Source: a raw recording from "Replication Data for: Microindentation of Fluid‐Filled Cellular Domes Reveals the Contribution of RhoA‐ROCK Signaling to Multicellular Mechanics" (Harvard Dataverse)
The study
The authors use cultured cell monolayers that form fluid-filled domes, places where the layer lifts off the dish. They indent domes with a micro-tensiometer to test how RhoA-ROCK signalling affects multicellular mechanics. The deposit does not state cell type or species; a lab sheet suggests iPSC-derived choroid-plexus-like epithelium (inferred).

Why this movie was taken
It belongs to a permeability assay with 4 kDa dextran. Nine fields were each recorded twice at '0hr' and twice at '2hr' of Rho activation, with no untreated time-matched control. This is field 2, first of four recordings, the baseline before activation. Live cells are seen from above in one confocal plane (4x/0.2 NA, 3.04 µm per pixel, field 3.1 mm wide). Grey is 488 nm-excited fluorescence, inferred to be dextran; darker areas then have less dye in the optical section. There is no recorded cell label, domes are not annotated, and the bright specks are unidentified. Eight frames, 78 s apart, cover 0 to 547 s. Dextran addition time is not recorded, and no stimulus is recorded during the movie. Contrast is fixed within the movie, with the brightest specks clipped; brightness cannot be compared between movies.

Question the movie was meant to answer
Before Rho activation, how is the fluorescence distributed across the monolayer, and does it change over about 9 min?

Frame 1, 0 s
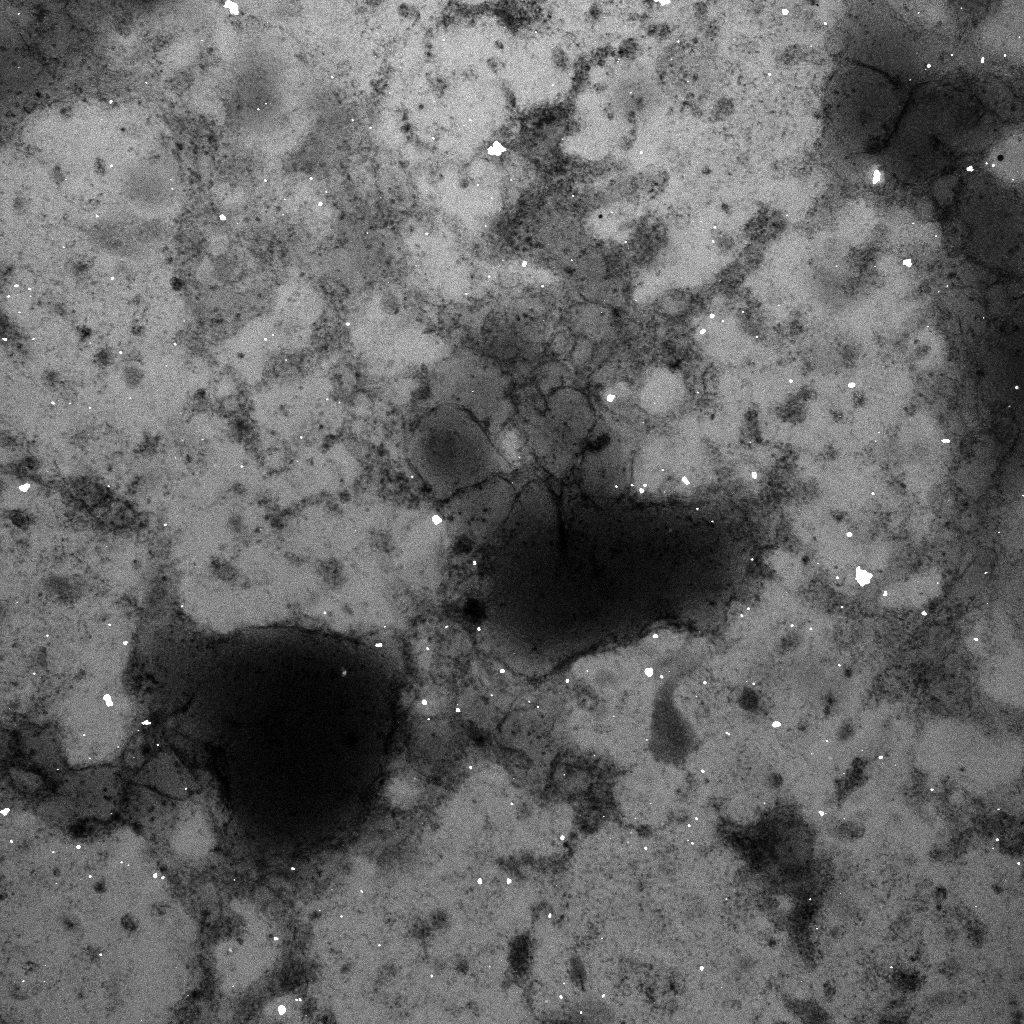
The system is a cultured epithelial sheet, possibly choroid-plexus-like, that separates the medium above it from fluid trapped beneath. In doming epithelia generally, cells pump ions toward their basal side and water follows. Tight junctions limit back-leak, so the fluid lifts weakly attached areas off the dish. Choroid plexus in the body is unusual in carrying its Na,K-ATPase on the apical side (PMC7915972) and secreting that way, so if that identity is right, doming implies some transport in the other direction. RhoA, through ROCK, drives actomyosin contraction, which helps set the tension on the sheet and its junctions. The later recordings ask whether activating Rho changes how easily 4 kDa dextran, a tracer that would cross mainly between cells, gets past this barrier; this one is the baseline.

At this moment the tracer, if the signal is dextran, is unevenly distributed. It fills broad areas but is scarce in two large compartments, one about 0.65–0.7 mm across and the other about 0.5 by 0.85 mm, and in others toward the upper and right margins. These are probably domes whose fluid largely excludes dextran, with a continuous sheet keeping it out. Thick tissue, or a sheet displacing dye from this deep optical section, could look similar. Thin, branching dark lines beside the compartments may be folds or ridges of cells, while the granular dark patches are probably cells or clusters displacing dye. One frame cannot show whether the exclusion is stable or dextran is still entering.

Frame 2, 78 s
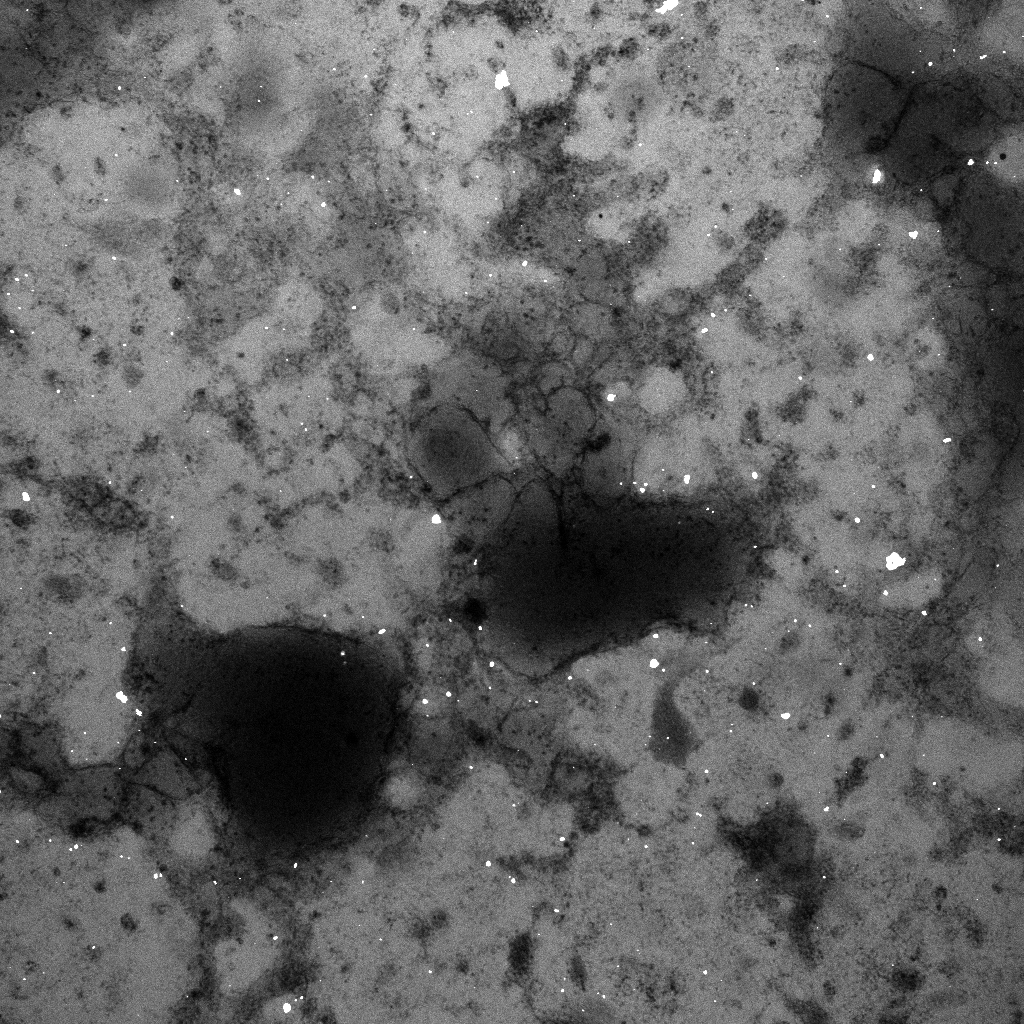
The sheet held its compartments steady over these 78 s. The two large probable domes keep their outlines and remain just as poor in tracer, and the fold-like lines beside them have not shifted, so neither swelling, collapse nor large-scale contraction is evident. If the signal is dextran, free diffusion would spread a molecule this small by very roughly 150 µm in this time. A wide opening along a rim should therefore have softened the margin visibly. Their persistence favours a continuous barrier, probably sealed by tight junctions, but slow leakage or a small hole could go undetected, and thick tissue displacing dye would look equally stable.

The fluid above the sheet is probably moving. Most of the specks that move shift only about 10–30 µm (0.1–0.4 µm/s), nearly all toward the upper margin, while a few larger ones cover 85–210 µm and many others stay in place. Even the slower drift far outpaces crawling cells: MDCK cells at a freed sheet edge advance about 4–11 µm per hour (PMC4831833). The mobile specks are therefore probably loose particles or dye aggregates carried by the medium, and the stationary ones are probably stuck to the sheet.

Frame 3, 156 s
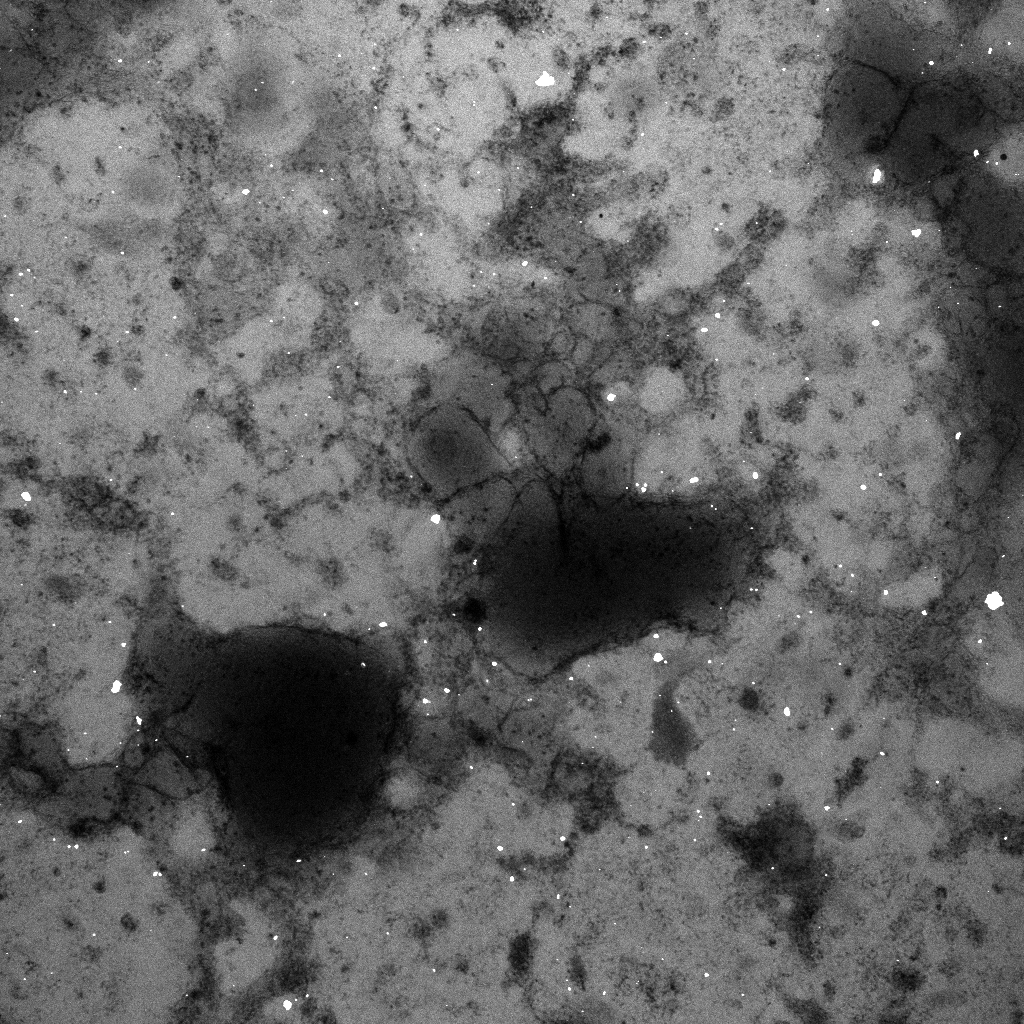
The sheet again holds its compartments. Both large probable domes keep the same outline and are just as poor in tracer, and the fold-like ridges beside them stay in place, which extends the stability to 156 s. Exchange with the tracer-rich fluid, if any, remains too slow to see. This does not mean that ion pumping has stopped: transporting epithelia typically move water at roughly 10–100 µm of fluid depth per hour, so a dome would gain only a few micrometres in this time, about a pixel at this scale.

The fluid above still appears to move, with most mobile particles again drifting about 10–35 µm toward the upper margin. The largest aggregates depart from this stream: one travels about 325 µm (4 µm/s) toward the right margin and another about 130 µm the same way, while two smaller particles go about 100 µm with the general drift and many others stay anchored. The large aggregates probably ride at a different height in slow convection, or roll along the sheet.

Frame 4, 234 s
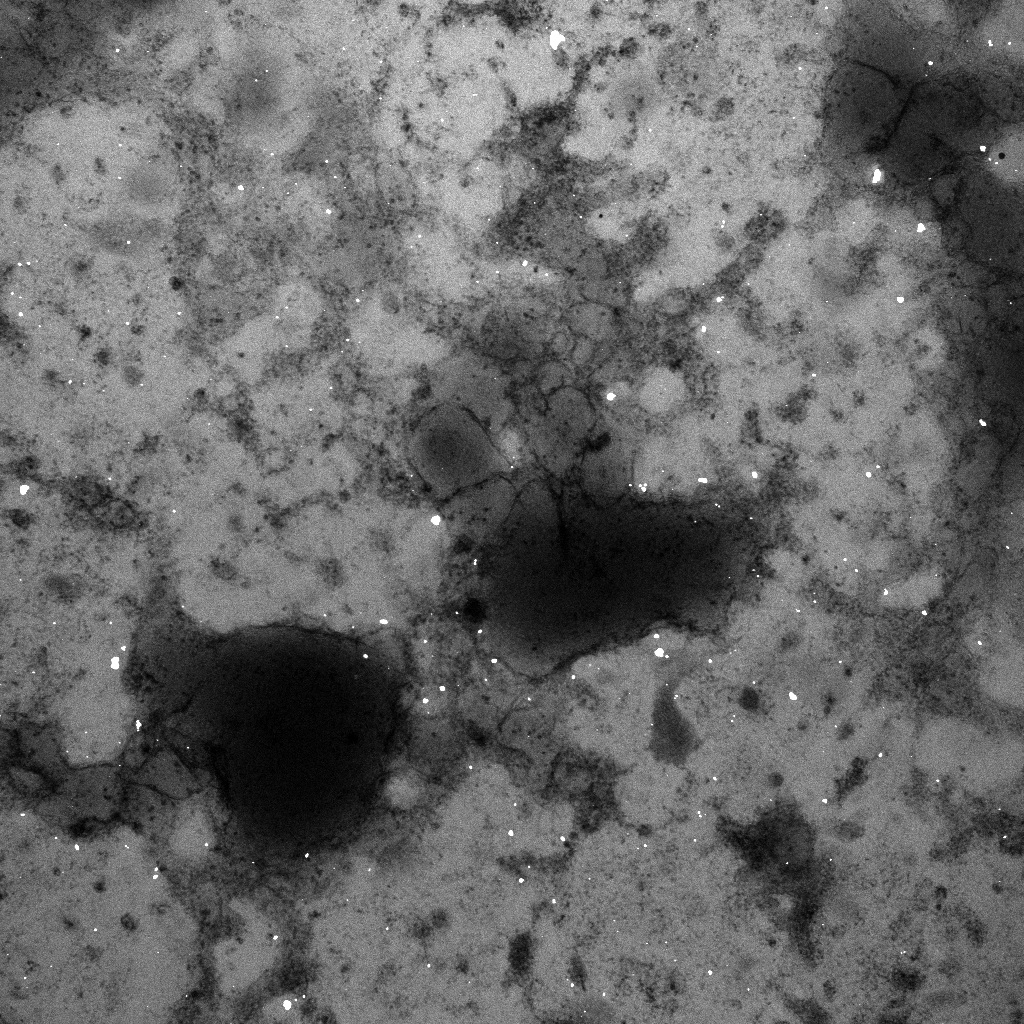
The sheet still keeps the tracer out of both large probable domes, whose margins, dark centres and neighbouring folds are unchanged at 234 s. The elapsed time now makes this a stricter test. Through open fluid, 4 kDa dextran would spread very roughly 250 µm in 234 s, most of the way from rim to centre of these compartments. A wide breach is therefore increasingly unlikely, if they are fluid-filled and the signal is dextran. Slow leakage between cells remains possible, and cells displacing the dye would look just as constant.

Flow in the medium probably continues at its earlier pace without disturbing the sheet. Most moving particles drift about 10–35 µm (0.1–0.4 µm/s), the fastest about 50–130 µm (up to 1.6 µm/s), mostly toward the upper margin, while many others stay fixed among the cells, probably stuck. The largest aggregate is gone; having been fast and close to the right margin, it probably drifted out of the field.

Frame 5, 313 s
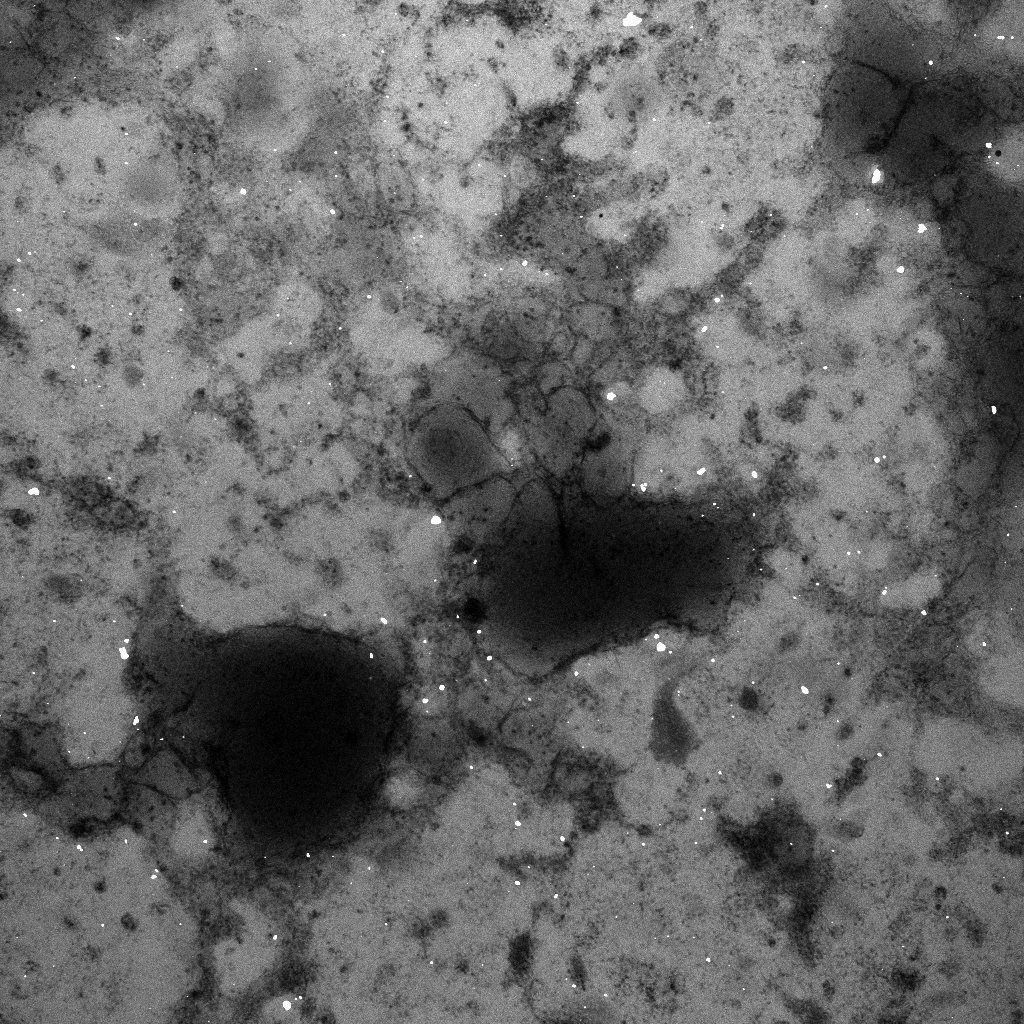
The sheet still keeps its compartments intact at 313 s. Both large probable domes and the smaller round one, about 0.3 mm across beside the dome nearer the middle, hold their outlines, and the neighbouring folds have not moved. The large domes pale gradually from a dark centre to parts of the rim, and this shading has not advanced inward. If dextran were entering freely through a wide opening, it would by now have spread very roughly 290 µm and flattened that gradient. The shading therefore more likely reflects the dome's sloping wall within a thick optical section than an invading front, though slow leakage stays below what this can show.

The medium keeps moving: most mobile particles drift about 10–40 µm toward the upper margin, as in earlier intervals, while one large aggregate near that margin covers about 235 µm (3 µm/s), probably at a different height. Many others remain fixed, probably stuck to cells. Particles are nearly absent from the two large compartments, with one in the lower and none in the other where their overall density would predict several. So the compartments probably displace the medium itself at this depth, as either domes or thick tissue would.

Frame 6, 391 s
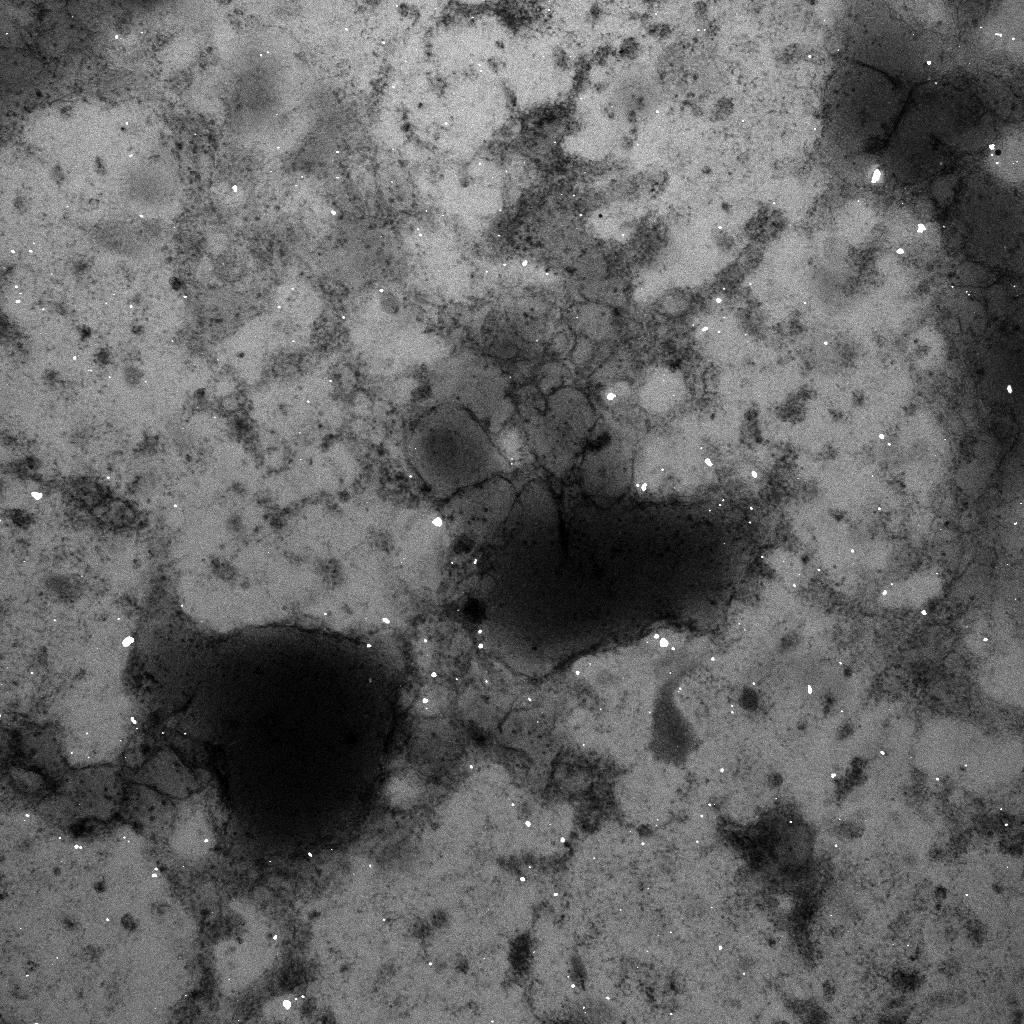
The sheet still holds its shape and keeps its probable domes poor in tracer at 391 s. Neither large dome's rim, dark centre or rim shading shifts, nor do the folds beside them or the fold entering the dome nearer the middle. If these are domes, such stillness suggests that tension in the sheet, partly set by actomyosin, roughly balances the pressure of the trapped fluid, although this top view would miss small height changes. In MDCK domes, depolymerising actin or inhibiting myosin II often makes dome formation fluctuate widely (PMC10690596). Free diffusion would by now carry 4 kDa dextran very roughly 330 µm, comparable to a dome's half-width, so a wide opening is harder still to reconcile with the dark centres; slow leakage is not.

Flow in the medium persists at much the same pace. Most moving particles drift about 10–35 µm (0.1–0.5 µm/s), about nine in ten toward the upper margin, with the fastest near 1 µm/s. The fast aggregate beside the upper margin is gone, probably carried out of the field. Many others stay fixed, probably stuck to the sheet.

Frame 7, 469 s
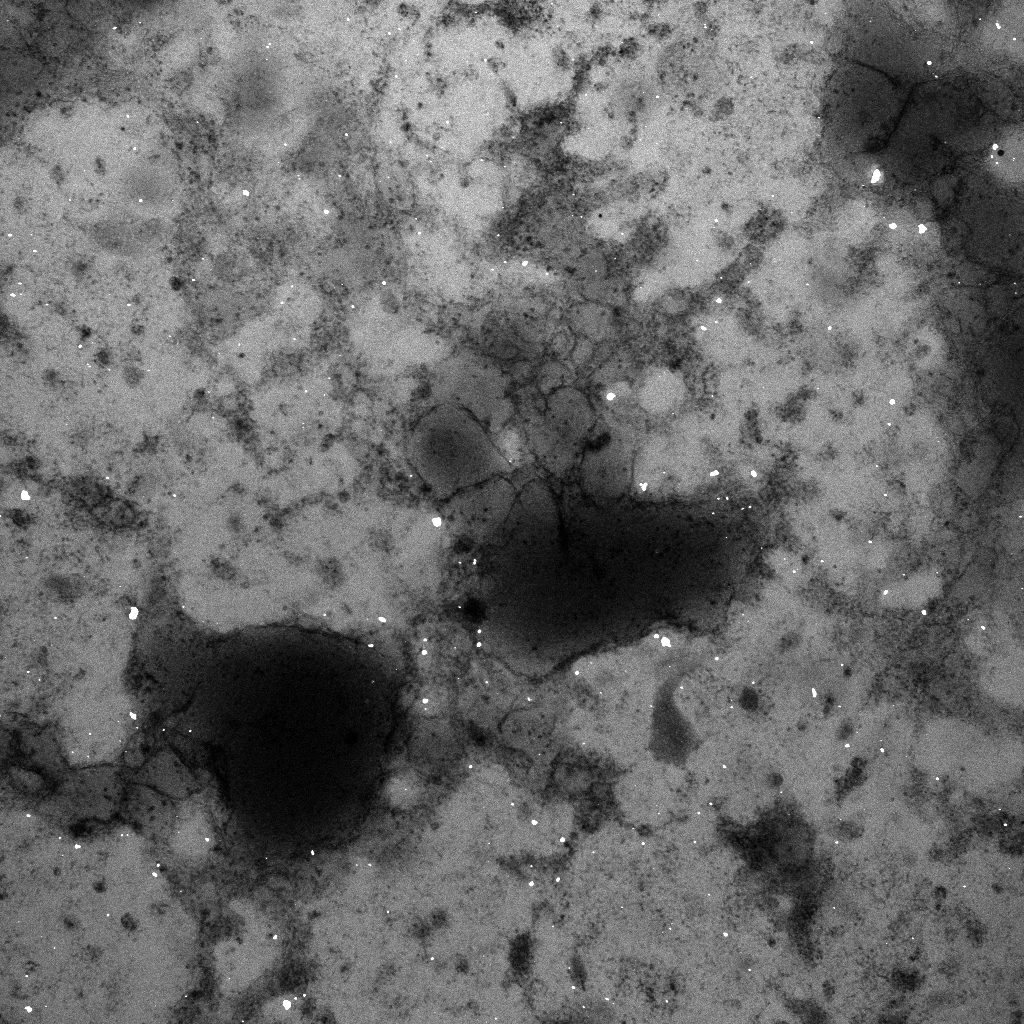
The sheet holds its barrier and shape through 469 s: both large probable domes stay just as poor in tracer, and their margins and adjoining folds do not shift. This stillness does not mean the junctions are inert. In other epithelia tight-junction complexes remodel continuously even at steady state (PMC7037368); in MDCK cells roughly 60% of the scaffold protein ZO-1 is mobile when followed for 10 min (PMC12346661). Such renewal would be invisible at this scale, so a constant outline cannot tell active upkeep from a passive structure. Displacement of dye by thick tissue, or leakage too slow to register, still cannot be excluded.

The medium still carries loose particles, most by about 10–45 µm toward the upper margin. A large aggregate beside the lower probable dome travels about 85 µm (1.1 µm/s) along its flank, while another farther toward the left margin moves about 35 µm on a different heading. Aggregates this large would diffuse only a few micrometres in 78 s, so local flow probably moves them. Neither the dome nor the cells beside the moving aggregate shift with it, and several other aggregates remain fixed, probably stuck.

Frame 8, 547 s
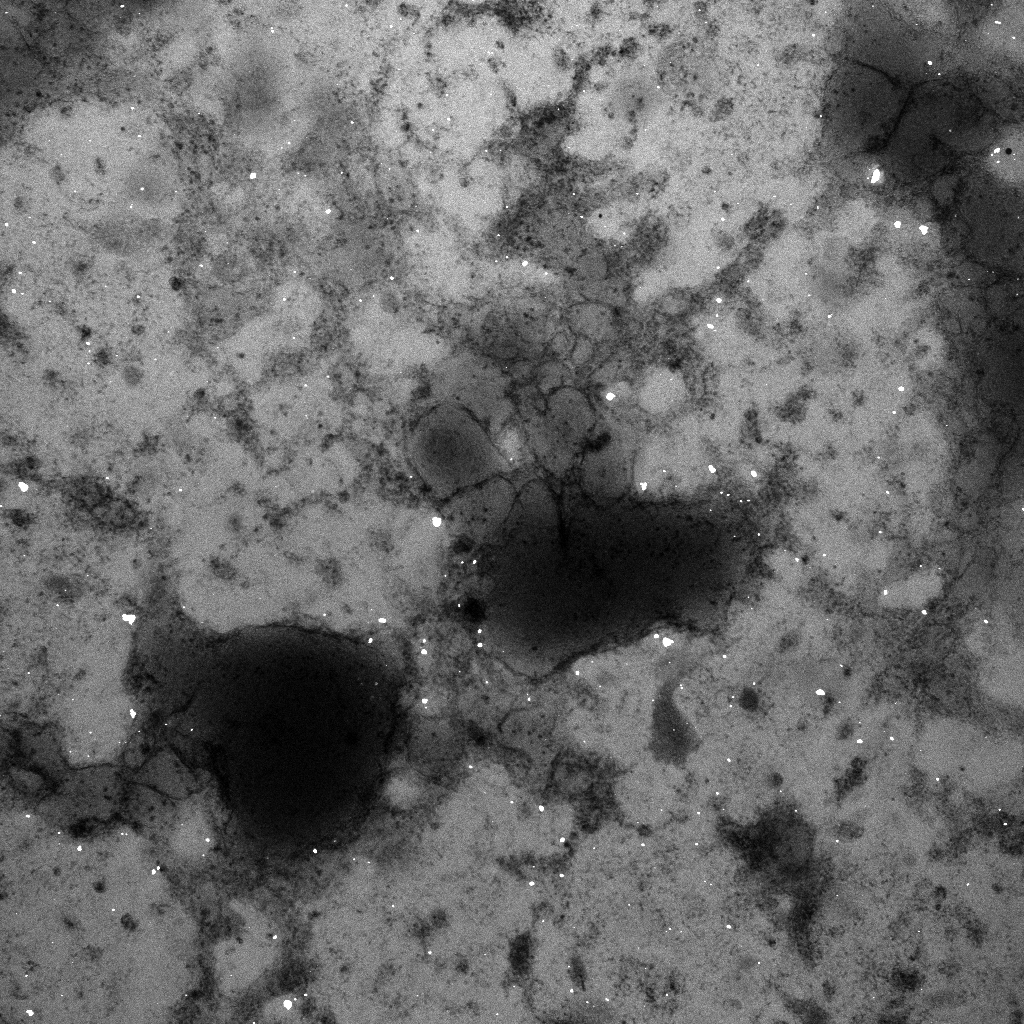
The sheet finishes the baseline with its compartments intact: both large probable domes and the smaller round one keep their rims, shading and adjoining folds to 547 s. Dome margins sampled on one side of each large dome stay within about 3 µm and their areas within about 1% of the start. The dark centres gain less than 1% of the surrounding tracer signal, once field-wide brightness changes of a few percent are allowed for. Free diffusion would now carry 4 kDa dextran very roughly 390 µm, enough to reach the dome centres through a wide opening, yet they remain tracer-poor. If the signal is dextran and these are fluid-filled domes, a continuous barrier fits best. Dye displaced by thick tissue, or leakage too slow to see over 9 min, remains possible.

Flow in the medium probably continues. Most moving particles drift about 10–40 µm (0.2–0.5 µm/s), chiefly toward the upper margin, and a few reach 45–55 µm, while others stay fixed. A dark, round body near the right margin also shifts by about 24 µm, probably loose in the medium. So, before Rho activation, the tracer's distribution is patchy and stable, but its permeability is not measured here.

